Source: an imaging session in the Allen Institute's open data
# An inhibitory ensemble in visual cortex that tends to rise when the mouse sets off again

The mouse in this session hardly ever stood still. It ran for 87% of an hour-long visual task, typically at 28 cm/s, and broke its stride with hundreds of stops, most shorter than a second. Those stops exposed a division among the inhibitory neurons of its primary visual cortex. Most of the active cells rose and fell with running speed. About sixty did something else: they sank during fast running and tended to rise together as the mouse set off again. These cells lay in two tiers, favoured the same three pictures, and were strongly driven by a film that suppressed the cells most tied to running.

The mouse also had a quirk. It almost entirely ignored one of the eight pictures in its task, although its inhibitory cells announced that picture's arrival about as well as any other's.

## The circuit and the experiment

Cortical inhibition comes from several families of cells. Parvalbumin (PV) cells inhibit the bodies of excitatory neurons. Somatostatin (SST) cells mainly inhibit their dendrites. VIP cells inhibit SST cells and are inhibited in return. Here all inhibitory families carried the calcium indicator jGCaMP8s, so they were watched side by side, but none could be identified. Every family name attached to a recorded cell below is a guess.

The recording covers 755 cell bodies in a column 400 µm wide, at eight depths from 52 to 390 µm, each sampled about 9.5 times a second. The mouse, a seven-month-old male, was at a late stage of training in change detection. A photograph flashed for a quarter of a second every three quarters of a second, and a prompt lick after a switch to a different photograph earned water. Five minutes of grey screen came before and after the task. The session ended with ten showings of a 30-second film.

Five changes came with free water. Of the other 284, the mouse licked in time for 108, licked just too late for 50, and did not lick for 124; two fitted none of these classes. It licked falsely at 5% of repeated pictures.

Activity is given in standard deviations (SD) of each cell's own signal. That signal includes imaging noise, so a few tenths of an SD shared by many cells is a large event. The glow of the surrounding axons and dendrites has been subtracted in full, because the dimmest cells carried it at full strength. This left 466 clearly active cells. The shallowest plane was too dim to contribute any.

## Two kinds of inhibition around a stop

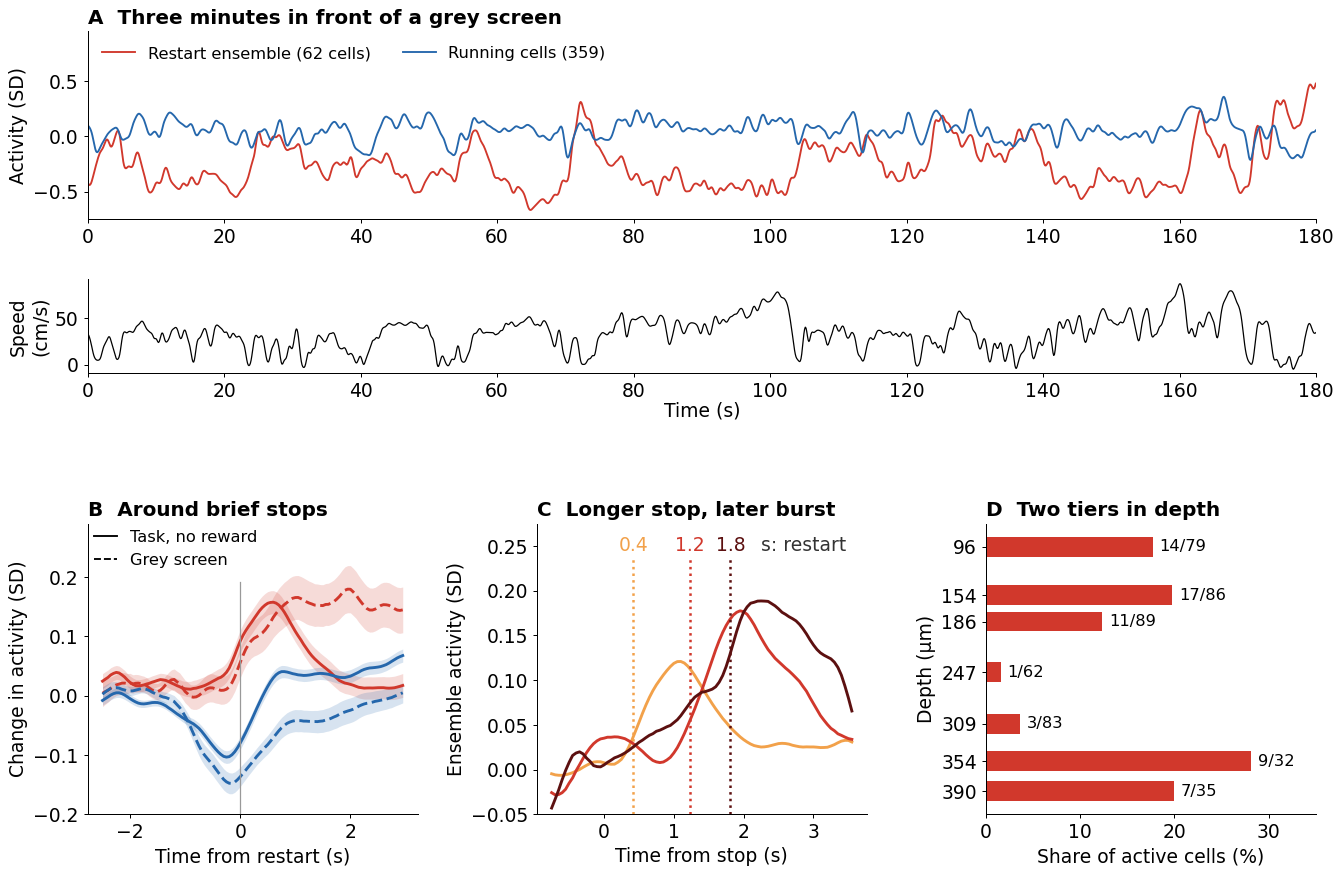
**1. Most cells follow speed, but one ensemble rises at the restart.** Grouped by how they fluctuated during the task, the active cells comprised 359 "running cells", a tight ensemble of 62, and 45 others. The ensemble is reproducible. Separate halves of the task yielded groups of 60 and 56 cells, with 51 in common. On the grey screen, which played no part in the grouping, its members still correlated with one another (0.17 per pair) and not with the running cells (0.00).

In front of that grey screen, the running cells' mean activity correlated with speed at +0.59 and the ensemble's at −0.32 (panel A). Yet the ensemble does not simply mirror speed. Across 231 unrewarded stops in the task, most of them pauses to lick, the running cells dipped by 0.10 SD while the wheel was still. The ensemble began to climb only just before running resumed and peaked 0.6 s after it, about 0.15 SD above its earlier level (B). Averaged over stops, 61 of its 62 cells rose. When the stop lasted longer, this burst waited: stops of about 0.4, 1.2 and 1.8 s were followed by peaks roughly 1.1, 2.0 and 2.3 s after the halt (C).

The burst is modest and unreliable. Activity rose at about two restarts in three, against about half of random moments. Restarts accounted for about 5% of the ensemble's fluctuation in the task, and the pictures for a third.

The rise needed neither pictures nor licking. It reached 0.14 SD after 59 stops on the grey screen, where it lasted longer, and 0.09 SD after 65 task stops without a lick. The background glow also rose at restarts, but it and brain movement are poor explanations, since the burst survived subtraction of the glow and neighbouring cells then did not share it.

One possible mechanism is a pulse of acetylcholine or another arousal signal at movement onset, followed by inhibition from the running cells once the mouse is up to speed. Another is an eye movement at the restart. Neither arousal nor eye position was examined, so both remain guesses.

**2. The ensemble occupies two tiers that act together.** It made up 17% of active cells at 96–186 µm, only 3% at 247–309 µm, and 24% at 354–390 µm (D above). The upper tier lies in layer 2/3, and the lower probably in layer 4 or at the top of layer 5. The lower tier is smaller and looser, with 16 members, a tenth of all cell bodies at those depths. Even so, an upper member resembled a deep member, about 170 µm or more below it (correlation 0.20), far more than it resembled the running cells of its own tier (−0.01). Deep members rose at restarts by 0.16 SD, while their neighbours changed by 0.01. They were not optical ghosts of upper members imaged at the same instant, since they did not lie beneath them. Four pairs in the upper tier may each be one cell seen twice.

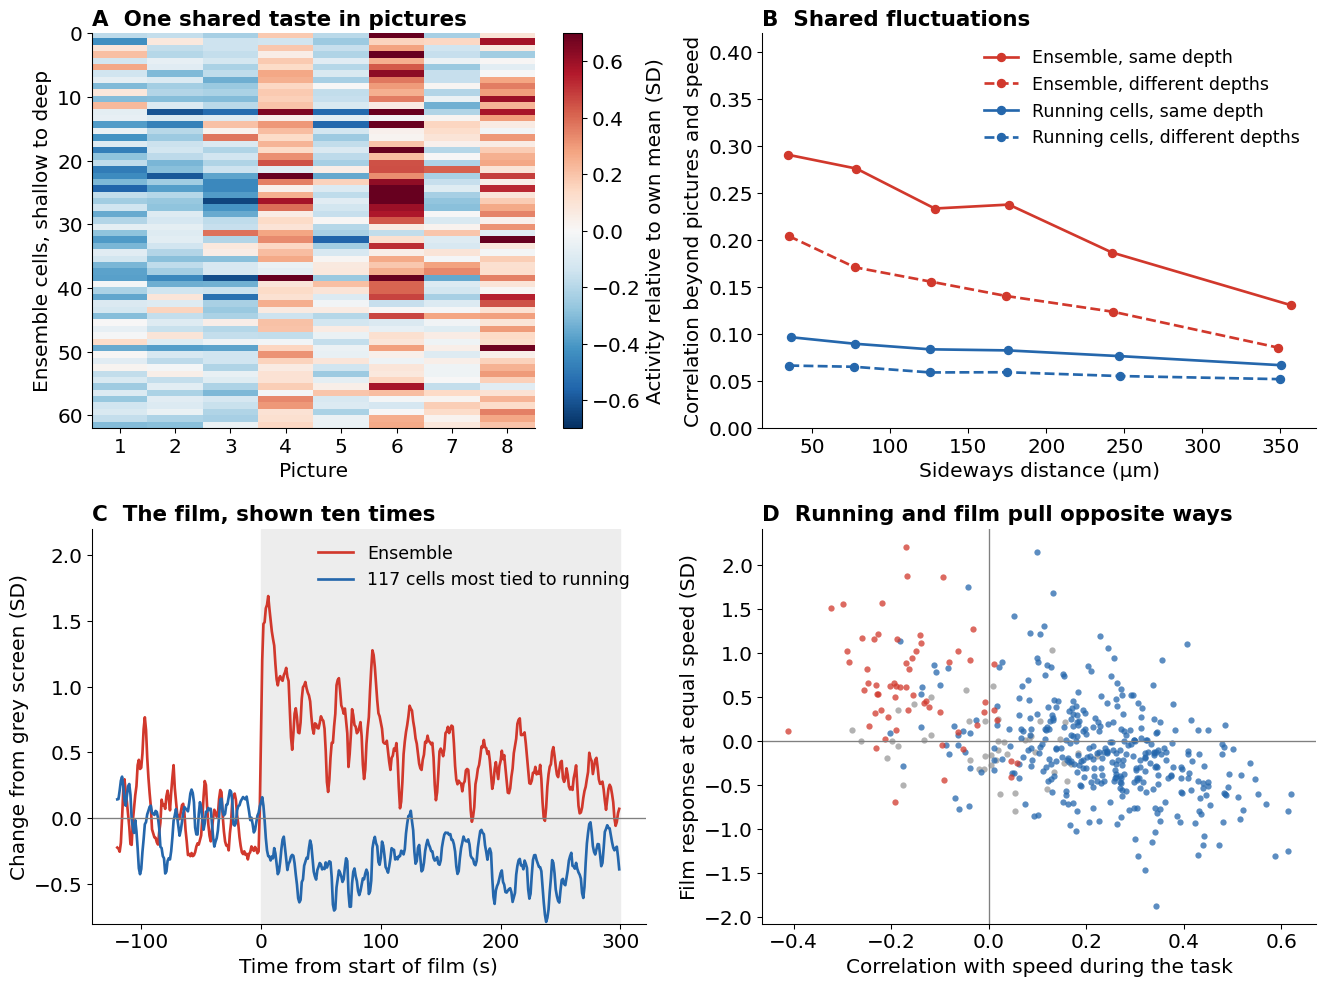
Members were scattered across the field with no detectable clumping, but distance mattered to their coupling (panel B). With the effects of pictures and speed removed, members at the same depth correlated at 0.29 when within 50 µm and 0.13 when over 300 µm apart. Running cells were coupled more weakly and more evenly, falling from 0.10 to 0.07. Across all active cells, this correlation fell from 0.07 within a plane to 0.04 at vertical separations above 140 µm.

Other work shows that SST cells of the Martinotti type are common in layers 2/3, also occur deeper, pool input from nearby excitatory neurons, and are often electrically coupled (reviewed by Yavorska and Wehr, 2016). That could produce such a locally coupled sheet, and Martinotti cells are my best guess for the ensemble. One fact counts against it. SST cells are usually enhanced by running during visual stimulation (Pakan and colleagues, 2016; Dipoppa and colleagues, 2018), whereas 45 of these 62 cells fell significantly with speed during the task and only one rose. Those studies compared running with rest, and this mouse offered little rest, but late in its few long stops the ensemble stood about 0.25 SD above its running level.

## What the cells see

**3. Each picture sets a lasting pattern of inhibition, and the ensemble shares one preference.** Of all cells, 488 (65%) distinguished among the eight pictures; none did when the picture sequence was shifted in time. In the ensemble, 56 of 62 cells preferred picture 4, 6 or 8, compared with 35% of other active cells (A above). These three pictures held the ensemble about 0.4 SD above the other five at equal speed. Some agreement is expected, because picture responses contributed to the grouping, but the same cells also cohered with no picture present.

The pattern outlasted each flash. Activity in the last 0.2 s of the grey gap identified the picture in 98% of held-out repeats, where chance is one in eight. It also gave way slowly. After a change that drew no lick, the first gap still looked like the old picture 65% of the time. By the fourth gap, the new picture was read correctly in 91% of cases.

This need not be a memory. Calcium clears slowly from cell bodies and could carry the pattern across the gap without any firing. The shared preference probably arises because ensemble cells pool much the same excitatory input. The pictures themselves were unavailable, so the feature they favour is unknown.

**4. The film drives the ensemble and suppresses the cells most tied to running.** The first showing lifted the ensemble 1.15 SD above its level on the preceding grey screen, several times the size of a restart burst (C above). The response faded to 0.24 SD by the tenth showing. It declined in 59 of 62 cells, and changes in speed did not explain the decline.

The 117 cells most tied to running, the top quarter of active cells, went the other way. At equal speed they fell by 0.39 SD, with 97 of them below their grey-screen level, and they stayed down as the ensemble faded. Across active cells, the more a cell followed running in the task, the more the film lowered it (D, with the ensemble in red, running cells in blue and others in grey). The rank correlation was −0.51, or −0.39 without the ensemble. Slow drift can mimic such a relation, but none of 151 overlapping sham onsets in the task produced one as strong as −0.51; the closest was −0.40.

VIP and SST cells are known to prefer weak and strong stimuli respectively, and to oppose each other (Millman and colleagues, 2020). A rich moving scene could tip that balance towards SST cells. A simple seesaw is not enough, though. The suppression persisted while the ensemble lost about four fifths of its response, so other inhibitory cells, or a loss of excitation, probably contribute.

## Signalling a change and acting on it

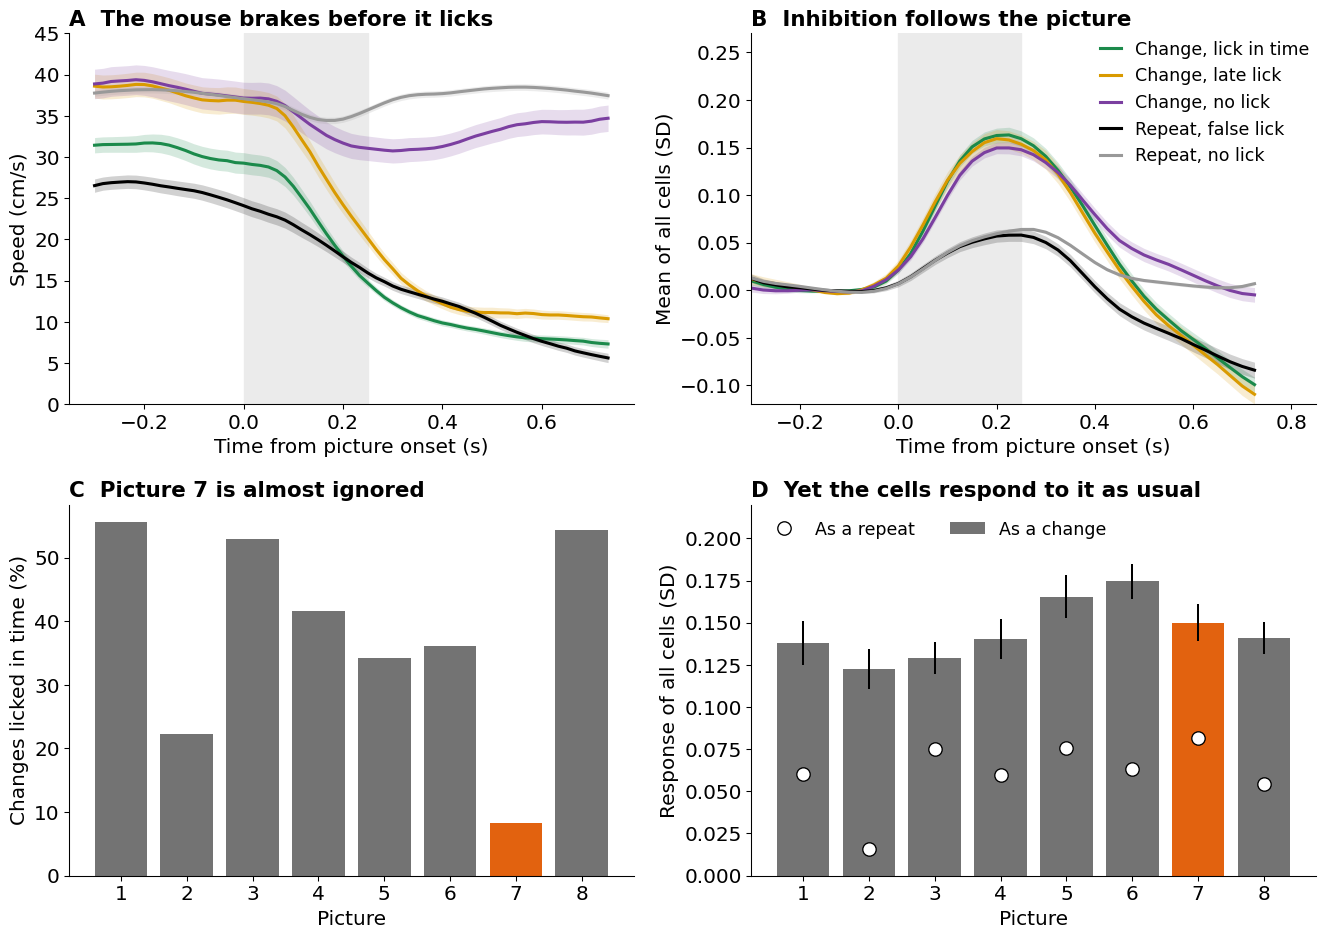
**5. Inhibition reports the change almost regardless of what the mouse does.** A new picture evoked 2.5 times the population response of the preceding repeat. Activity was significantly higher in 196 cells (26%) and lower in seven; some of this may be leftover glow from inhibitory fibres, which behaved alike. The extra response appeared 50–75 ms after picture onset, and by the second flash the response had returned to about its ordinary size. The mouse began to brake at about 100 ms (panel A), and its median successful lick came at 540 ms. Braking is therefore its first measured answer, and it braked hard on the late-lick trials too. Many apparent misses were slow detections.

The inhibitory response averaged 0.151 SD before timely licks, 0.148 before late licks and 0.140 when no lick came (B; the slow sampling blurs the onset). It was still 0.129 when the mouse neither licked nor slowed. Success fell from 61% in the first half hour to 20% in the second, while the response barely moved, from 0.147 to 0.144 SD. There was a small link to action: after allowing for picture, speed and time in the session, timely licks followed responses 0.024 SD larger than those with no lick (p = 0.04).

False licks showed little sign of a phantom change. The response before 119 of them was 0.057 SD, against 0.060 for ordinary repeats. The pattern across cells resembled a change in about 8% of them in the first 160 ms, against 5% of repeats, and somewhat more often later in the flash. The mouse was already slowing before those flashes appeared, but neither the ensemble nor the running cells gave clear warning beyond what speed, picture and time predicted.

The likely source of the change response is adaptation. Repeating a picture weakens the excitatory pathways it uses, a new picture recruits fresh ones, and inhibitory cells sum the result. The speed of the response fits that account. Its size says little about the decision to lick, though the neighbouring excitatory neurons, which were not recorded, might say more.

**6. One picture reaches the cortex but barely reaches behaviour.** The mouse licked in time for 3 of 36 changes to picture 7, against 105 of 248 changes to the others (C). Two of those three licks came within 0.2 s and were probably lucky. It slowed by only 1 cm/s for this picture, against 17 cm/s for the rest.

Yet the inhibitory cells responded with 0.150 SD to picture 7 and 0.144 to the rest (D). A change detector built from the cells' responses to the other pictures caught 75% of changes to picture 7. The equivalent figure for the other pictures was 68%, at a threshold that flagged 5% of repeats. Picture 7 did evoke the largest response as a repeat, which makes its change stand out less. But picture 3 had a similarly small margin and drew timely licks 53% of the time.

The mouse's stride offers a clue. Repeated flashes of the other seven pictures slowed it by about 2–5 cm/s on average, whereas picture 7 was followed by a slight speeding up. Across just eight pictures, the size of this small check predicted success at changes (correlation 0.92, or about 0.7 without picture 7). My guess is that the mouse had learned to brake for some visual feature that picture 7 lacks, rather than for change as such. That feature could lie in a part of the screen that this small patch of cortex does not see.

## When inhibition falls

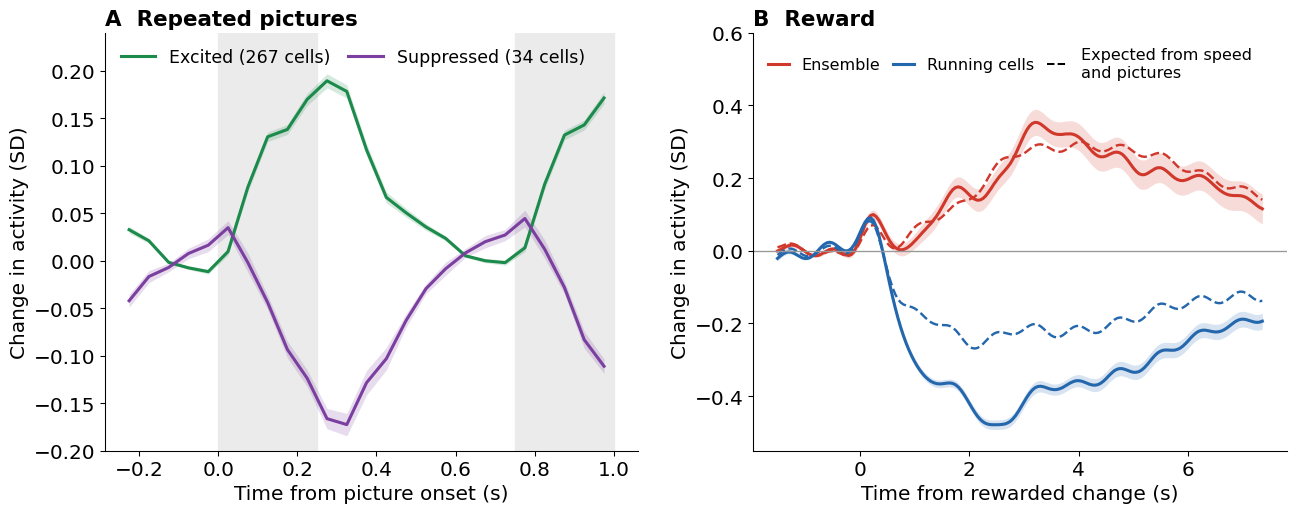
**7. A small group is suppressed by each flash and climbs between flashes.** Repeated pictures excited 267 cells (35%) and suppressed 34 (4.5%). The suppressed cells reached their lowest point about 0.3 s after onset, then climbed through the gap until the next picture cut them off (panel A). Eighteen of them lay at 186–247 µm, and 29 were also lowered by the film, as were just over half of all active cells. The small check in stride is an unlikely cause, since picture 7 lowered 28 of the 34 as well.

These counts depend heavily on the surrounding glow, which itself flashes strongly with each picture. With the lighter, standard subtraction, 630 cells appear excited and only seven suppressed. Much of the seemingly universal flash response thus belongs to the mesh of inhibitory fibres and cannot be assigned to single cell bodies. The climb, however, showed in about nine in ten suppressed cells with no subtraction at all.

VIP cells are known to be suppressed by familiar pictures in this task and to ramp up between them (Garrett and colleagues, 2020), so these may be VIP cells inhibited by flash-driven neighbours. No flashes were omitted here, so the climb could be either anticipation or plain recovery.

**8. The pause to drink brings a long lull in most of the inhibitory population.** Between 1.5 and 3 s after a rewarded change, 419 cells (55%) were below their earlier level and 81 (11%) were above it, including 36 ensemble members. The running cells fell by 0.43 SD and had not fully recovered after 7 s (B). Their relation to speed and pictures, measured away from rewards, predicted a fall of only 0.23 SD.

The ensemble rose by 0.18 SD in the same window and peaked near 0.35 SD at about 3 s, as the mouse got moving again. It could easily be mistaken for a population of reward cells, but speed and pictures predicted the same 0.18 SD. Its rise needs no reward signal.

The lull may not need one either. One second after a change, the running cells had fallen as far on late-lick trials, which earned nothing, as on rewarded ones (0.32 against 0.34 SD). They then recovered sooner, as the mouse ran on. In 22 long unrewarded stops, which came in slower stretches, they sat 0.38 SD below their running level, against 0.45 during drinking. Movement-related and arousal inputs are probably withdrawn together whenever the mouse makes a long halt, and water may mainly keep it halted.

## What this adds up to

In this one column of one mouse, two groups of inhibitory cells fluctuated almost independently. A broad population was most active during steady running. A small, two-tiered ensemble came forward strongly at the start of a film and for certain pictures, and more weakly at restarts. Riding on both was a fast signal of picture change that the animal was free to ignore. Molecular identity is known to predict how inhibitory cells follow behavioural state (Bugeon and colleagues, 2022), so the session makes a testable prediction: the restart ensemble should prove to be largely one cell type. If that type is the Martinotti cell, the dendrites of excitatory neurons tend to receive a little extra inhibition as this mouse sets off.

